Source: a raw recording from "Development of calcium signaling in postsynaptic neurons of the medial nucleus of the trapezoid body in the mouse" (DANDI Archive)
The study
The MNTB is an auditory brainstem relay of glycinergic neurons, each driven by a giant glutamatergic synapse, the calyx of Held. The authors imaged calcium in slices from mice aged one day to three weeks, spanning hearing onset (about day 12), during transmitter receptor agonists or trains of electrical stimuli, to ask how receptor-mediated calcium signalling changes with age.

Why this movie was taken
It is one of many recordings across ages and agonists, not chosen for its content and possibly uneventful. Here AMPA, an agonist of AMPA-type glutamate receptors, was applied to an MNTB slice from a female mouse at postnatal day 7. Dose and application times are not stored. Widefield GCaMP fluorescence brightens as calcium rises. Left: fluorescence, fixed contrast, not bleach-corrected. Right: dF/F against the first 40 s, roughly bleach-corrected, smoothed, background not subtracted; black -7.5%, dark grey none, white +22.5%. Paired light and dark edges there suggest tissue movement; slowly darkening cells may be bleaching; horizontal bands or uniform shifts may be optical. Clip 0 to 594.9 s, 100 frames about 6 s apart (every second raw frame), pixels binned 4x4, no motion correction. Scale not recorded; the view may be rotated or mirrored.

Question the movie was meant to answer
Does calcium in MNTB neurons change during the AMPA recording at this age and, if so, when, in which cells and for how long?

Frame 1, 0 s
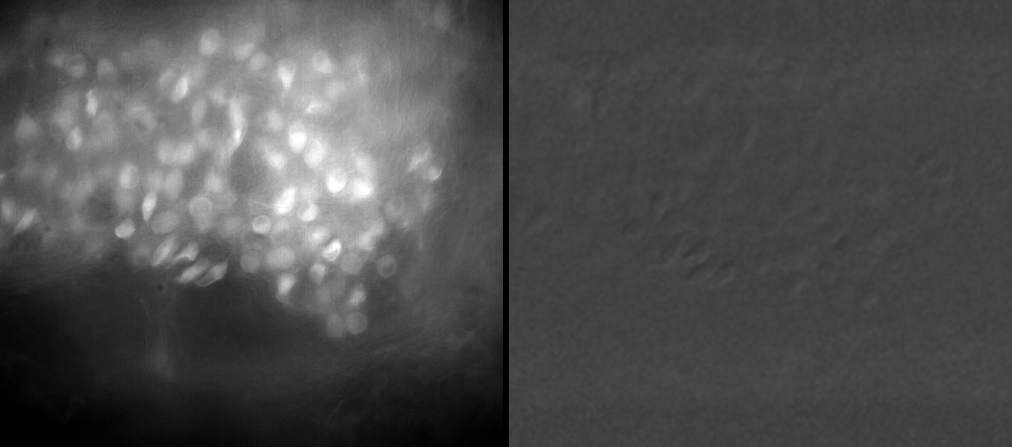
The MNTB principal neurons are at rest, with calcium near its baseline. They form a dense cluster of rounded GCaMP-expressing cell bodies, sharply bordered on one side by dim tissue with few labelled cells. In some somata the indicator fills a rim around a darker centre, probably cytoplasm around a nucleus that largely excludes GCaMP. Others are bright throughout, which could reflect stronger expression, focal depth, indicator in the nucleus or poor health, so brightness alone does not rank their calcium.

In the intact brainstem, each of these glycinergic neurons is driven by one calyx of Held, whose glutamate opens AMPA and NMDA receptors. At postnatal day 7, before hearing onset, the calyx is known to be still maturing, and the young neurons fire largely to spontaneous cochlear activity, which a slice lacks. Bath AMPA should bypass release and depolarise the neurons directly. Calcium could then enter through voltage-gated channels and through AMPA receptors lacking edited GluA2, with pumps, exchangers and buffers clearing it afterwards.

No cell stands out from the dF/F baseline, as expected inside the reference window. The faint paired edges around somata along the nucleus border fit slight tissue movement, not calcium signals.

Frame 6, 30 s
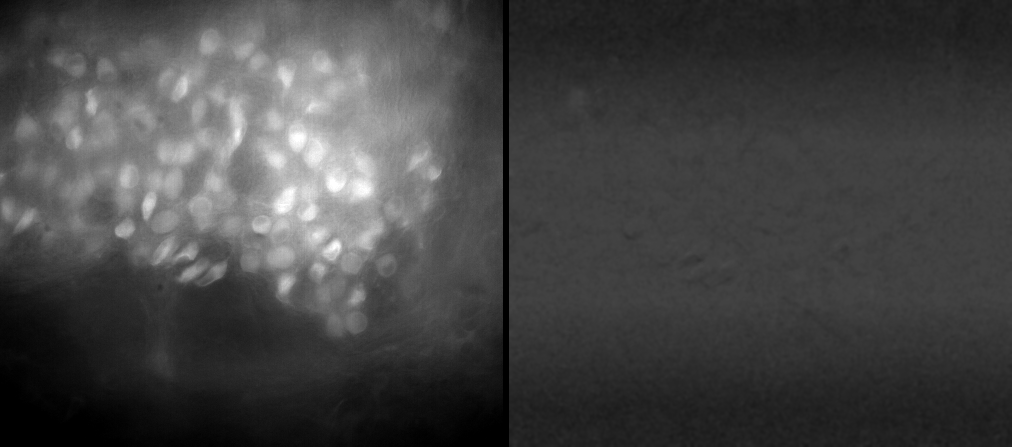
Most MNTB neurons stay at rest, with no coordinated calcium rise across the nucleus in the first 30 s. Their somata keep essentially the same GCaMP brightness, and dF/F stays close to baseline throughout the cell cluster. Either AMPA has not yet reached them at an effective dose, or any depolarisation so far admits too little calcium to detect. With the application time unknown, this quiet period says nothing about whether they can respond.

One cell is probably active on its own. A soma-sized patch among the blurred cells, on the side of the nucleus away from its sharp border, is slightly raised at 0 s, falls back within about 12-18 s and jumps up again between 24 and 30 s, by a little under 1% of its fluorescence. It has no dark partner and its neighbours do not share it, so a repeated spontaneous calcium transient in an out-of-focus neuron or glial cell fits. Two rises are too few to call it a rhythm. The dark bands at 12 and 30 s cross labelled and unlabelled tissue alike and vanish in between, so they are probably uneven illumination rather than falling calcium.

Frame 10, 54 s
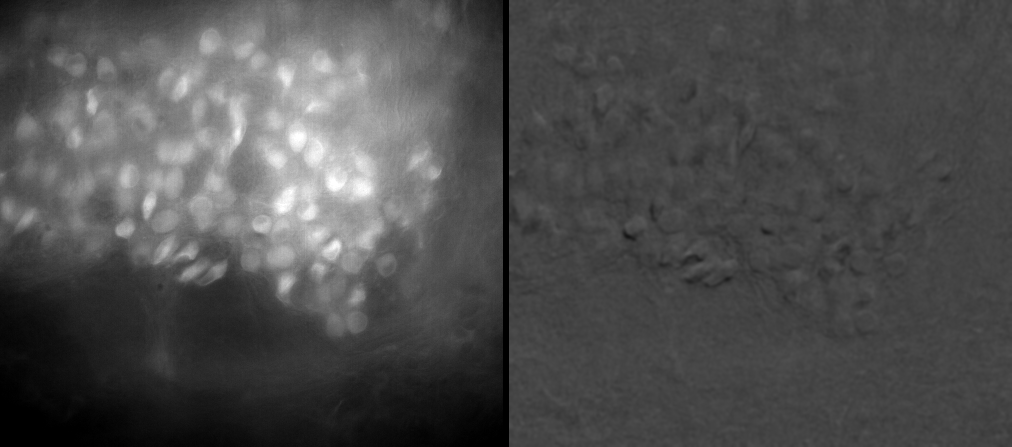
The MNTB neurons still show no clear calcium response; what grows over this interval is a slow displacement of the tissue around them. From about 36 s, and more strongly by 48-54 s, many somata gain a dark crescent, often on the side facing the sharp nucleus border, with a paler area beside it. Fine fibre-like strands among the border cells show the same relief. A calcium rise should instead brighten whole cell bodies, and their GCaMP fluorescence is almost unchanged.

The slice is probably creeping sideways or in depth, perhaps as it settles or the perfusion changes. AMPA-driven swelling is conceivable, since ion entry draws in water, but swelling should push out cell margins on all sides, so the one-sided edges favour a shift. A few border somata look slightly paler inside, which movement could explain, though a very small calcium rise could be hidden there. The faint brightening at 30 s did not persist, so it does not mark the start of a sustained response.

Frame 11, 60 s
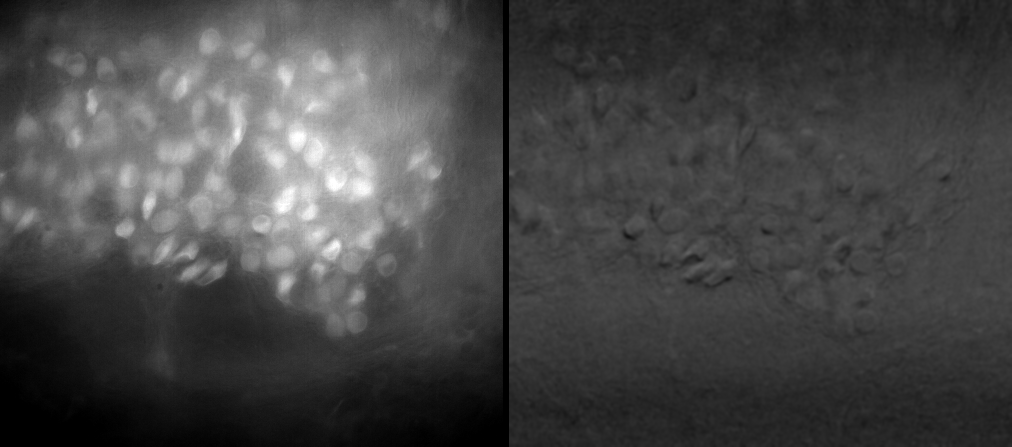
Most MNTB neurons remain close to resting calcium at 60 s. Several somata along the sharp nucleus border look very slightly paler across the whole cell body, but once the slice's displacement is allowed for, none brightens by as much as 1% over its surroundings. These pale discs are therefore not evidence of AMPA-driven calcium entry.

The one soma-sized patch that was raised at 0 and 30 s, on the side of the nucleus away from its sharp border, jumps up again at 60 s. A third transient at the same interval, each rising within one 6 s step and decaying over about 20 s, makes spontaneous rhythmic calcium activity in a single neuron or glial cell probable. It was under way from the start, so it does not mark the agonist's arrival.

Uneven light is the likely source of the broad dark bands, which cross both the neuron-rich and the sparsely labelled tissue and are too uniform to be falling calcium. If stray background light dipped, dim neuropil would lose proportionally more signal than bright somata, leaving the cells relatively pale. The border crescents change little within one frame because the slice creeps slowly, at about one twenty-fifth of a soma diameter per minute.

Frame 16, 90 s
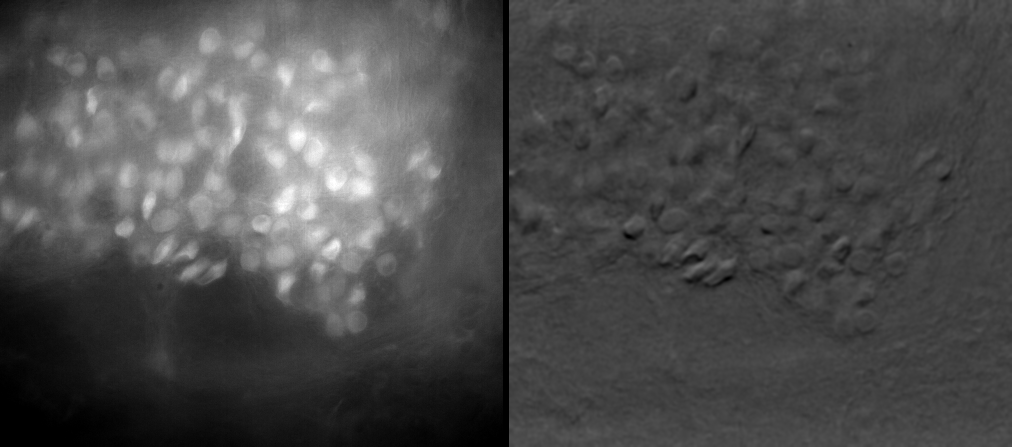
One MNTB neuron, or a neighbouring process at its depth, probably has a brief calcium rise while the rest of the nucleus stays near rest. A soft, soma-sized patch in the middle of the cell cluster, beside a dim gap among the labelled cells, brightens in dF/F at 78 s, is weaker at 84 s and is no longer distinct by 90 s. It has no dark partner and its neighbours do not share it, so it fits calcium entry followed by clearance better than tissue movement. Spontaneous spiking could cause this, as could early AMPA exposure, or a glial calcium event. One brief event cannot separate them.

The pale border somata have not grown clearly brighter, which argues against a building AMPA response. Some stay faintly pale at 90 s although the dark bands have largely gone, so a passing light dip does not fully explain them. Their one-sided edges ease at 66 s and deepen again by 84-90 s, consistent with continued slice movement.

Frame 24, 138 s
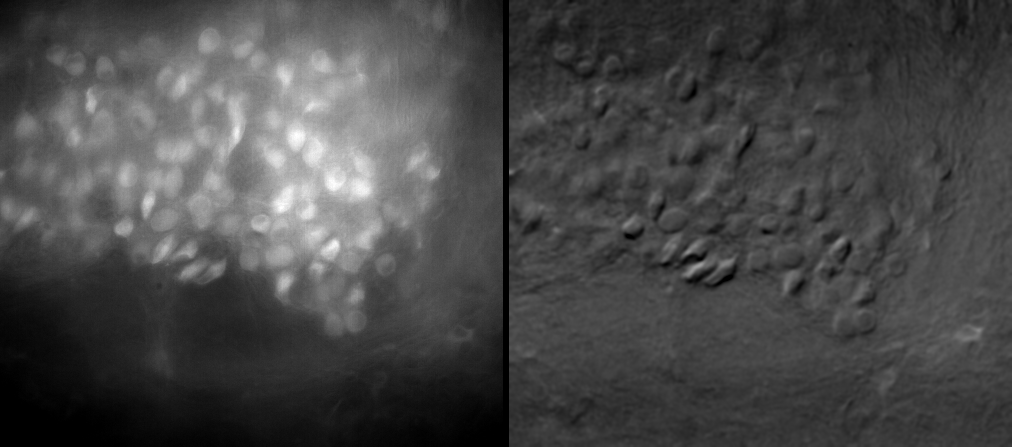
Calcium has probably begun to rise outside the main MNTB cluster. Between 132 and 138 s, an angular cell in the sparsely labelled tissue beyond the end of the nucleus brightens in both GCaMP fluorescence and dF/F. A second, fainter cell deeper in that tissue brightens too, with a diffuse haze between them. The cells have no matching dark edges and were almost invisible before, so calcium entry fits better than movement.

Near-simultaneous onset in separate cells, with haze that could be neuropil or out-of-focus processes, suggests a shared stimulus, possibly AMPA arriving from that side. Spontaneous activity remains possible, and the cells could be non-MNTB neurons or glia; their shape alone does not decide.

The MNTB principal neurons show no comparable whole-soma rise. Their one-sided edges deepen from about 108 s, indicating continued slice displacement, while the darkening across the far side of the field is too broad to read as falling calcium. Whether the signal persists or spreads into the nucleus will test the agonist explanation.

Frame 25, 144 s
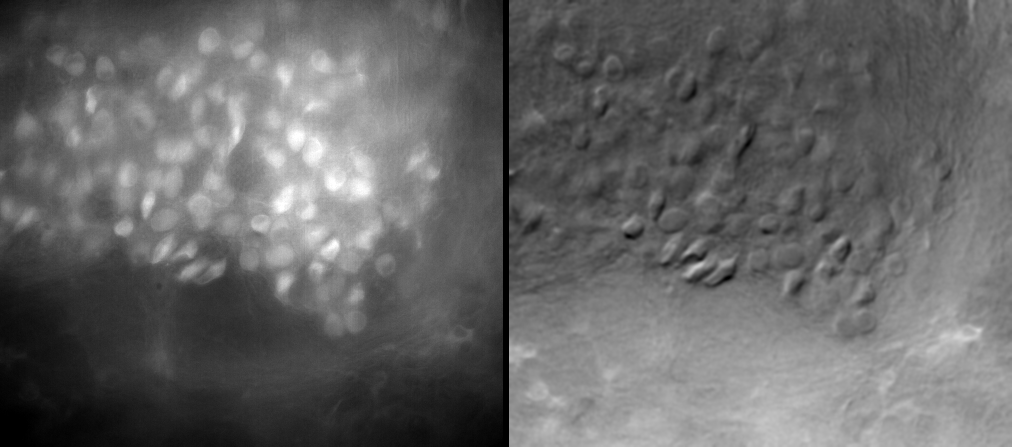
Calcium now rises across the slice, and a minority of cells inside the MNTB join in. Between 138 and 144 s at least eight soma-sized spots scattered through the nucleus brighten together, most by about 1-2.5% above their surroundings. Most lie on visible labelled somata, have no dark partner and were flat one frame earlier, so near-simultaneous calcium entry fits better than movement. Their share in dF/F looks small because bright tissue and out-of-focus light dilute it; most other somata show no separate rise.

The sparsely labelled tissue responds more strongly, by roughly 8-10% against about 2% over the nucleus. The angular cell stays active with a bright streak leading toward the nucleus, a group of cells in the far corner lights up, and the haze follows fibre-like strands and cells with processes. That pattern fits axons, neuropil and glia more than stray light, though some added light cannot be excluded.

A shared onset in widely spaced cells is what arriving AMPA should produce. In other AMPA recordings of this dataset, including one from the same animal, fluorescence begins to rise at about 150-170 s, so a common application just before this moment is likely, though not recorded. Neurons could load calcium through voltage-gated channels; some glia elsewhere admit it through AMPA receptors themselves (PMC6788192).

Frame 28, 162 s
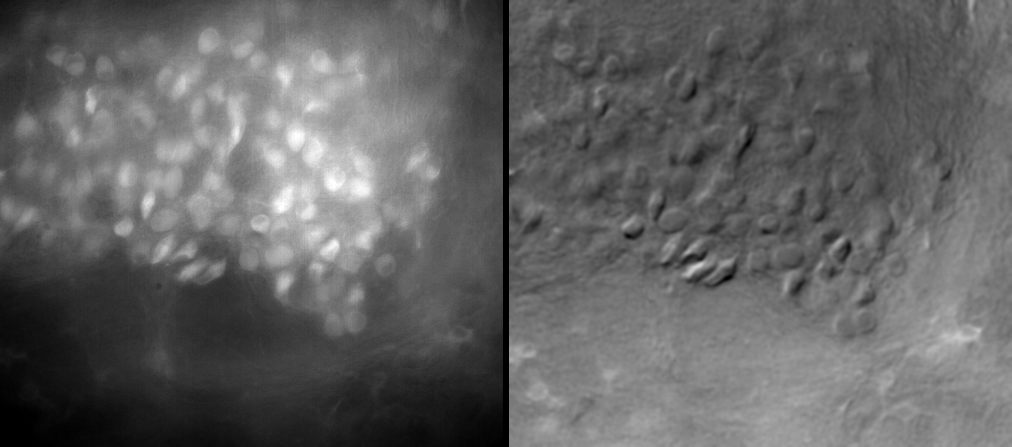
The MNTB cells that responded at 144 s are already recovering, while cells outside the nucleus hold their calcium. Most of the brightened somata peak at 144-150 s and are back near their earlier level by 162 s, so their transients last only about 12-18 s. That fits a short burst of calcium entry ended by desensitisation, spike block or efficient clearance. Recruitment is slightly staggered: a soft, soma-sized patch at the edge of the nucleus, on the side away from its sharp border, rises sharply at 150 s and keeps about two thirds of its peak at 162 s, and one or two others also lag by a frame.

In the sparsely labelled tissue the diffuse signal peaks at 150 s and has lost about a fifth by 162 s. The angular cell, the streak beside it and the corner group stay clearly brighter than their surroundings. Slower decay there could reflect sustained receptor activation, weaker extrusion or a glial calcium event prolonged by internal stores. The haze starts with the cells and follows the same strands, so much of it is probably calcium in fine processes.

The rhythmic soma in the nucleus fires again at 162 s, close to its usual interval, so the agonist has not silenced it.

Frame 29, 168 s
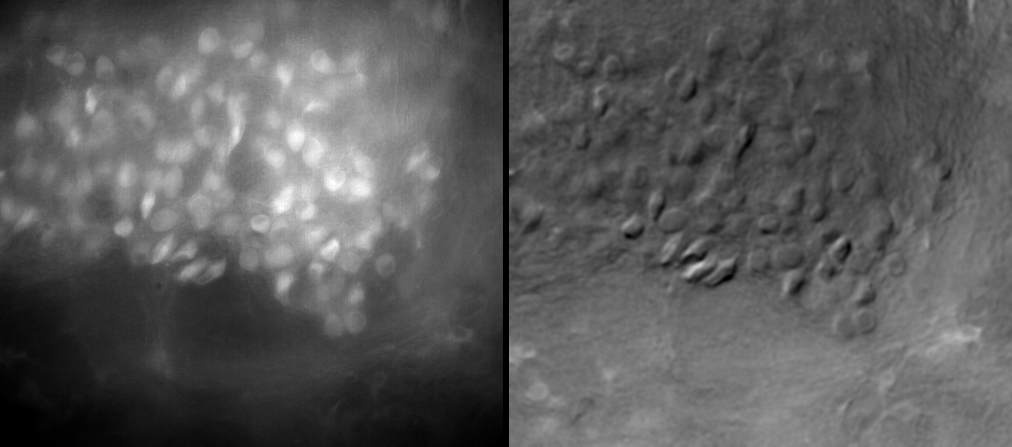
Calcium outside the MNTB continues to settle, with the responding cells outlasting the diffuse signal around them. By 168 s the haze in the sparsely labelled tissue has fallen to roughly 55% of its peak, while the angular cell keeps nearly all its contrast against its immediate surroundings, and the corner group persists. Most of the angular cell's apparent dimming is therefore the shared haze, not clearance from the cell itself. Contrast that lasts 30 s after onset is longer than a single brief spike burst would normally leave, so sustained receptor activation or a slow glial calcium event fits better.

Inside the nucleus, most somata that brightened at 144-150 s are back at rest. The soft patch at the nucleus edge still holds about half of its peak, and a second soma and one at the end of the cluster farthest from the angular cell decay slowly too. The principal-cell response is thus brief and partial: a small minority take on a detectable calcium load and clear most of it within about 20 s. No further somata are recruited.

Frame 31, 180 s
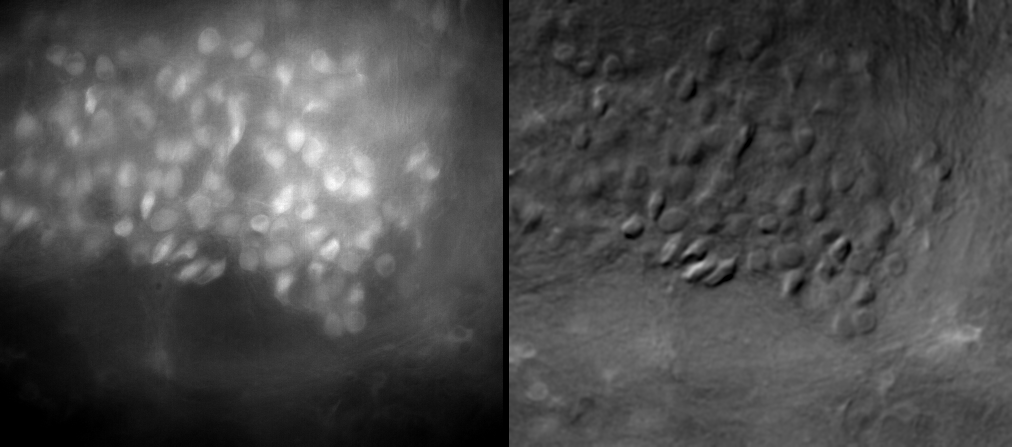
The cells that responded outside the MNTB still hold raised calcium, while the signal shared by the whole slice keeps falling. The angular cell and the streak beside it stay distinct at 180 s, more than 40 s after onset, and keep most of their contrast as their surroundings darken. The corner group and the fainter cell deeper in the sparse tissue also remain visible. Continued calcium entry during AMPA exposure, or slow clearance after it, could maintain this; a prolonged glial event remains possible.

Two processes darken the field. The sharp loss toward two opposite sides at 180 s is another passing light band. Beneath it, tissue the band does not reach declines smoothly from frame to frame, which continues the decay of the diffuse response. The sparse tissue is still above its level before the response, whereas the nucleus has dropped about 1-2% below it.

The MNTB somata that took part have returned to rest, apart from the soft patch at the nucleus edge, which keeps about a third of its peak. That slow tail, in one cell among faster neighbours, suggests a different cell type, a larger calcium load or a cell that clears poorly.

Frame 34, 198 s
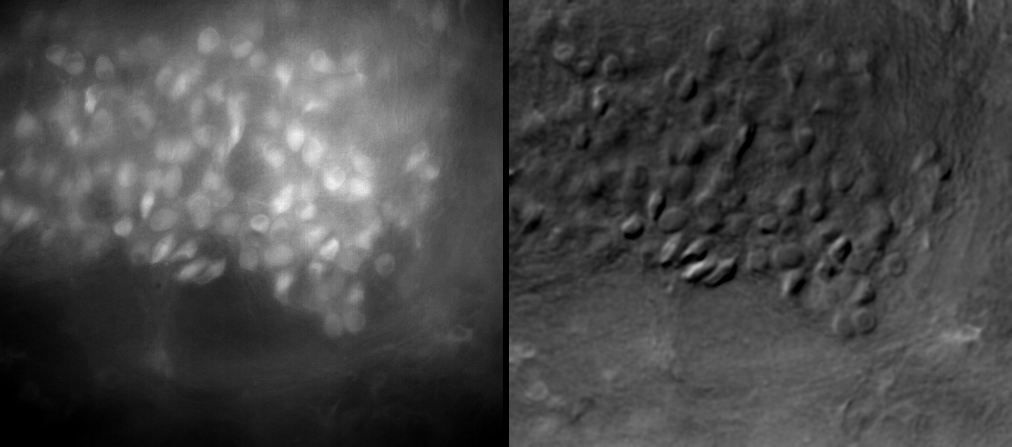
Calcium in the responding cells outside the MNTB is now subsiding, slowly and unevenly. The angular cell stays clear of its surroundings at 198 s, about a minute after onset, with roughly three quarters of its peak contrast, but the halo around it has shrunk and the signal is now mostly confined to the cell body and the adjoining streak. The corner group keeps about half of its peak contrast, and the fainter cell deeper in the sparse tissue fades too. Because contrast falls as well as brightness, calcium clearance explains this better than the light level alone.

Such a gradual decline would fit fading AMPA receptor drive, through desensitisation or washout, with extrusion and uptake catching up. A long glial event ending would look similar.

No further MNTB somata respond, but the rhythmic one fires again. The nucleus as a whole has slid to about 3% below its level before the response, a change of some 5% since 162 s and faster than its earlier bleaching. The sparse tissue has only just returned to its starting level. Calcium falling below rest, acid quenching of the indicator after strong receptor activation, or dimmer light could each cause this; the recording does not separate them.

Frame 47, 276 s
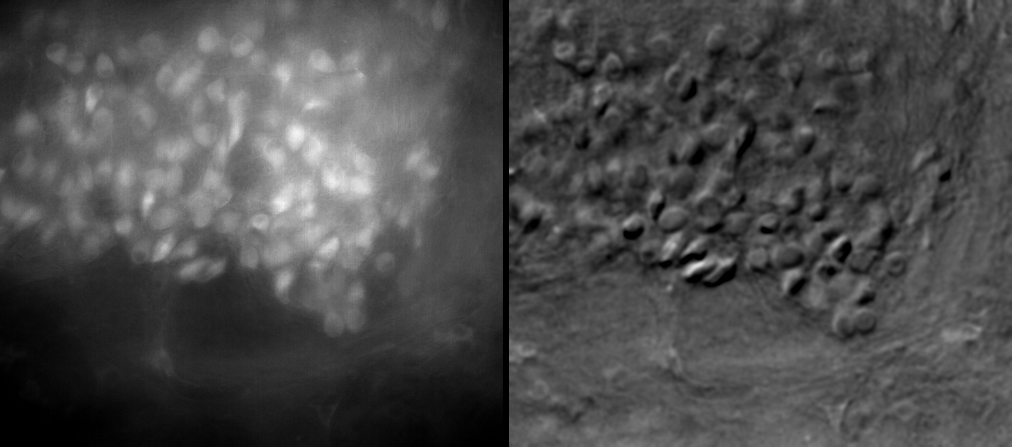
Calcium in the responding cells outside the MNTB keeps declining towards rest. The angular cell is still distinguishable at 276 s, more than two minutes after onset, but with only about a third of its peak contrast, and the corner group has nearly merged with its surroundings. This slow tail fits waning receptor drive with gradual clearance, or a long glial event.

Two small cells with branching processes become clearer in the sparse tissue, one from about 222 s and both by 252-276 s. Their shape suggests glia or small multipolar neurons. Calcium could be rising in them, but many MNTB somata lose their sharp rims over the same period, so the slice is probably shifting in depth and bringing these cells into focus.

The principal neurons show no new abrupt calcium event after their brief response. One soma continues its regular transients, at about 240 and 276 s, now some 36-42 s apart. A few somata and blurred patches within the cluster look paler by 264-276 s, but they drift up slowly while sideways creep, nearly stalled during the response, has resumed at its earlier rate, so displacement and focus could produce this. A small, late calcium rise cannot be excluded.

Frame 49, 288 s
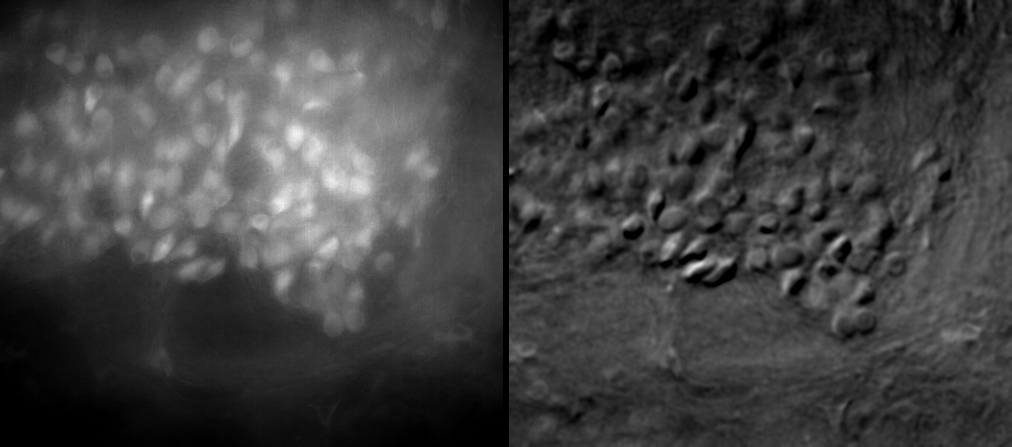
A single MNTB neuron may be starting a new calcium rise while the rest of the nucleus stays quiet. One soma along the sharp border, toward the end of the cluster farthest from the angular cell, edges up from 282 s and is slightly brighter again at 288 s. The gain is under 1% and could still be movement, so only continued growth would establish calcium entry.

Dimming at 288 s crosses the nucleus and sparse tissue together, strongest toward two opposite sides of the field, after almost no change at 282 s. Calcium clearance would not follow a broad gradient across unrelated cells, so uneven light is more likely.

The angular cell beyond the end of the nucleus still stands faintly above its surroundings, consistent with slow clearance or weak continuing receptor drive. The branching cell farthest from the nucleus loses much of its pale outline in the dimming, which weakens the case that its calcium was rising. The paired edges along the border look unchanged over 12 s only because the slice moves slowly; its creep continues at nearly the average rate.

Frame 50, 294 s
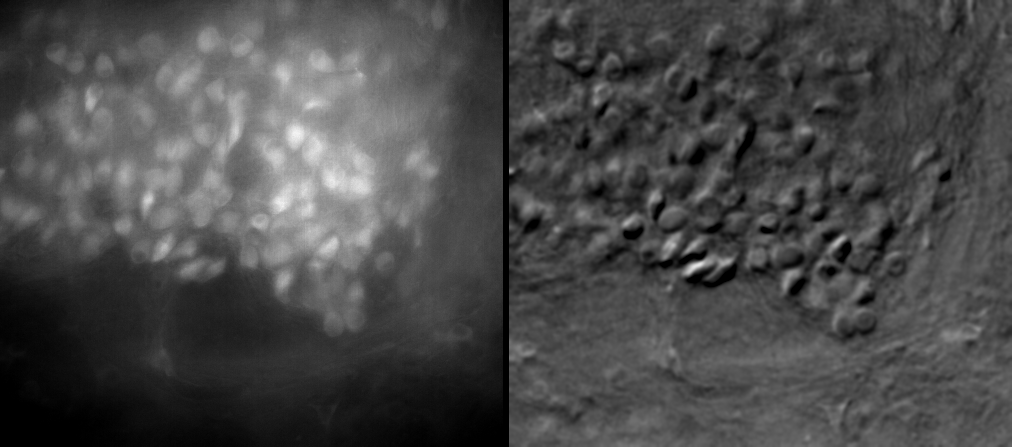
The border neuron that began to brighten at 282 s rises a little further at 294 s, so a new calcium event there is becoming more likely. The change is still only about 1% of its fluorescence, and no other soma clearly joins it. A slow start, over several frames, would fit gradual depolarisation or store release better than a single spike burst.

Elsewhere the dimming seen at 288 s reverses within about 6 s, lifting the dF/F of the sparse tissue and, less strongly, the nucleus. Calcium is unlikely to fall and recover across unrelated cells and cell-poor tissue in such a smooth pattern, so this supports a passing change in light or stray background.

The angular cell stays faintly paler than its surroundings, but brightens no more than they do, so its residual calcium signal has not been renewed. The branching cells also follow the general lift. The fading of the farthest one at 288 s was therefore probably optical and says little about its calcium either way. The other principal neurons keep the same paired edges while the slice continues its slow creep.

